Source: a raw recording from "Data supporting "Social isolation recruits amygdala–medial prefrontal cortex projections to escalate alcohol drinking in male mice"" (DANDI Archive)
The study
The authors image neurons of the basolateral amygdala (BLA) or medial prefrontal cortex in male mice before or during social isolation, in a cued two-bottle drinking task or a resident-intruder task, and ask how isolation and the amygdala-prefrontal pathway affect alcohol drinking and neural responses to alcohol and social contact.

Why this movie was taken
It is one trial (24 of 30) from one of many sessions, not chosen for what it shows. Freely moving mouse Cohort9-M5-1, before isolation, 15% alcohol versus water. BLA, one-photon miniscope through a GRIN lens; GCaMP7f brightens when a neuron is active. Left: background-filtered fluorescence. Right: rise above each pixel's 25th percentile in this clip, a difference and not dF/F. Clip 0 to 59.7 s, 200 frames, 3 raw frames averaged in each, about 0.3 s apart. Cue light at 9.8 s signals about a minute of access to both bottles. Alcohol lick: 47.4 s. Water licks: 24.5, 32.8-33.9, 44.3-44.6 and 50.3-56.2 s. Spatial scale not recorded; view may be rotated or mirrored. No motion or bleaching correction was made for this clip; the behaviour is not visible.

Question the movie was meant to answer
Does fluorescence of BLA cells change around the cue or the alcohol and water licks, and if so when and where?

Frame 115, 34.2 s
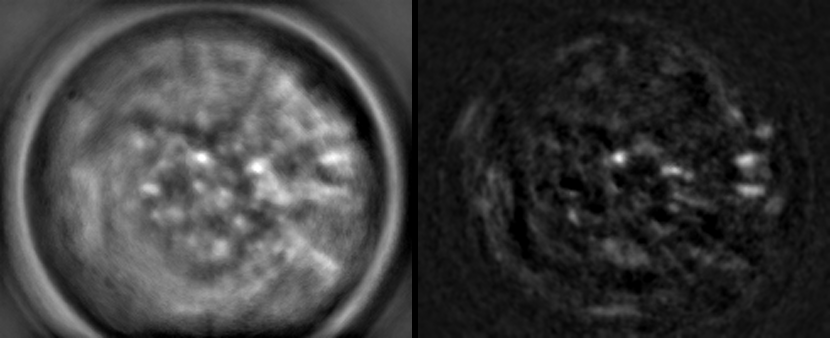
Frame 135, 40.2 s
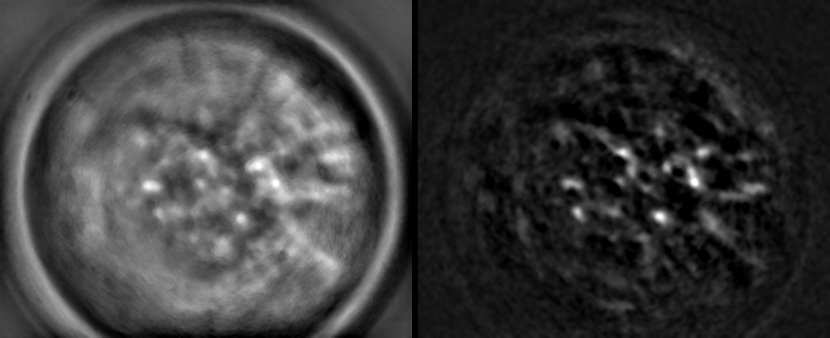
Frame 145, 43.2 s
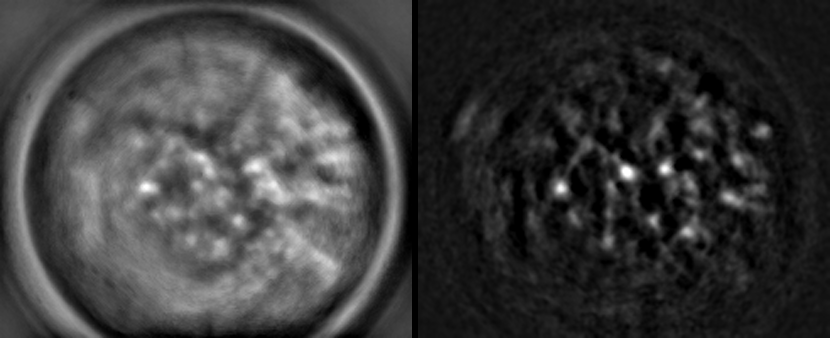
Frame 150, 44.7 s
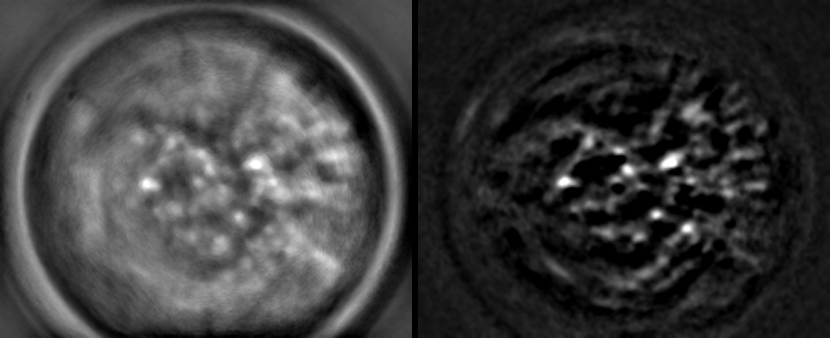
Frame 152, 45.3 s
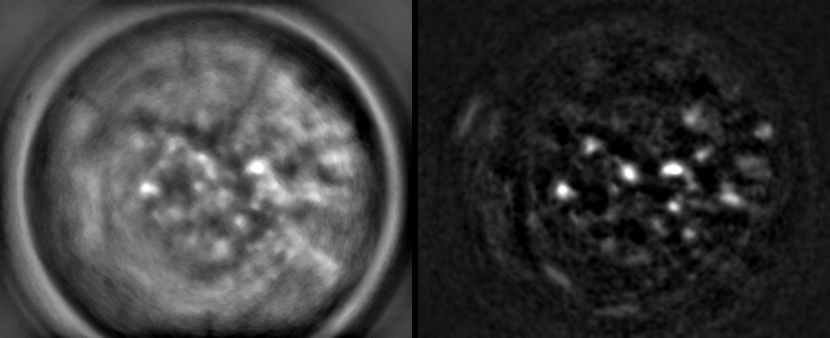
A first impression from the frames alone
Dense recruitment at 36.5-39 s, followed by a different active set before most of the drinking. In the frames, about ten neurons begin to brighten within roughly 2.5 s, with no cue or lick. They are densest around the post-lick cell. The upper central soma's lower neighbour also starts at about 38 s and stays high through the later bouts. The active set after 39 s differs from the set at 27-35 s. I infer that this could be a change of network or motivational state before the drinking at 44-56 s, rather than a response to a stimulus. A movement or arousal event, or chance in a single trial, could also explain it.

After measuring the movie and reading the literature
Eleven amygdala neurons switch on between licks
In one trial of one mouse, 11 of 39 measurable amygdala cells began to brighten within about two seconds when no cue came on and no lick was recorded, more than chance predicts in most tests, but what the animal was doing is unknown and the event was seen only once.

What the animal was doing is unknown, and no second trial of this mouse can be examined, so neither cause nor repeatability is tested. One stringent motion regression also removes the effect, though it is a weak test.

What is seen: a few seconds after a short water bout, and about six seconds before the next lick, 11 of 39 separable amygdala sources began to brighten between 36.6 and 38.4 s. Rotating each cell's onsets in time gives p about 0.002 for that density anywhere in the clip, and <0.001 to 0.02 over twelve detector settings. No other cluster exceeds chance. The grouping is looser than 'together' suggests: seven rise fast, four slowly, and fast risers alone give p 0.16 or 0.04 depending on the window.

Could the picture have made it? I measured the left panel, so the right panel's percentile baseline sets no onset times. Averaging three raw frames limits timing to 0.3 s; my smoothing blurs it further. The stored band-pass filter hides diffuse, field-wide changes and can darken surrounds, but would not create separate soma-sized spots 30-45 px apart. The one-minute excerpt is the greater limit: chance was judged from this clip alone. Registration strengthens the cluster and static structures keep constant gain. Two of eight patches shift unusually across the event and hold 3 of the 11 cells. Five of six regressions on motion, focus and diffuse light keep the cluster (p 0.005-0.045) and recover 12 of 12 planted events; the sixth loses the cluster, and 5 of 12 planted events.

The first reader's cell is right: the lower neighbour turns on at about 38 s and remains high. The changed active set is real (4 sources, then 15, with 2 shared), but such turnover is ordinary for its lag, and the population step, although the clip's largest, lies within shuffled limits (p 0.28). Only 3 of the 15 are active during the longest bout. A lasting pre-drinking state is therefore not supported.

No other movie shows a significant cluster (0 of 5), an absence informative in two, one of them BLA. Other lick events here are followed by two cells, not eleven, but were shorter.

The source paper mentions neurons responding to non-task-related events. What is left as new is one grouped onset between bouts. I infer that the cells followed something the animal did or sensed; a delayed response to the bout, a state change, chance and residual artefact remain. Behavioural video and the other trials would decide.

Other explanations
(1) Delayed response to the 32.8-33.9 s water bout, 0.14. For: all 11 onsets fall 2.4-4.8 s after its last lick. Against: the same interval holds 2, 2 and 2 cells after the 24.5 s and 44.6 s water licks and the 47.4 s alcohol lick; those were only 1-3 licks, so one six-lick bout cannot exclude it.
(2) Motivational or network state change before drinking, 0.12. For: mean activity is raised from about 39 to 47 s; 9 of 15 sources active at 39-44 s are active at 44-47 s. Against: 3 of 15 are active at 50-56 s, when 18 of the 22 licks after 39 s occur; turnover is ordinary for its lag and the population step is within shuffled limits (p 0.28).
(3) Chance, 0.08: usual p 0.002-0.02, but 0.16 with fast rises only, and the window was first picked by eye.
(4) Motion, focus or shared-light artefact, 0.08: two of eight patches shift unusually and the harshest regression removes the cluster, though that test is weak (7 of 12 planted events found); discrete spots, flat static gain and five other regressions speak against it.

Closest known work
Nearest opened: PMC13633117 (passages opened): same data and task; single neurons responsive to non-task-related events. Left as new: only the grouping of 11 of 39 onsets between bouts in one trial, with no cause.
PMC13596657 (passages opened): BLA ensembles recruited by imposed interneuron rhythms, one-photon imaging; same idea of recruitable ensembles, but evoked and not during drinking.
PMC6281657 (passages opened): BLA imaging; most neurons show 'only spontaneous activities' to a given stimulus, noise correlations fall with learning; stimulus-aligned, not between bouts.
PMC11316773 (passages opened): BLA miniscope imaging in feeding; no synchronous event of this kind in the passages read.
PMC8917207 (search abstract only): PV-driven synchronised bursts and state transitions in BLA, in fear.
From memory, not found in the searches: Gründemann 2019, Fustiñana 2021, Courtin 2022 on BLA ensembles for behavioural states, exploration and goal-directed action; leads, not tests.

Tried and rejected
Frame-wide motion as cause. Light shared between neighbours. Focus change by static gain. Sign-inverted traces. Special density around the post-lick cell: not beyond the central box. Unusual turnover: rejected by lag-matched comparison. Unusual size of the population step: not beyond shuffle, p 0.28. Cue-evoked cluster at about 13 s: within chance. Similar clusters after other lick events: none. Whole-trace regression on all patch motions: removes the cluster but loses 5 of 12 planted events. Repetition in other movies: none, limited power in three of five.

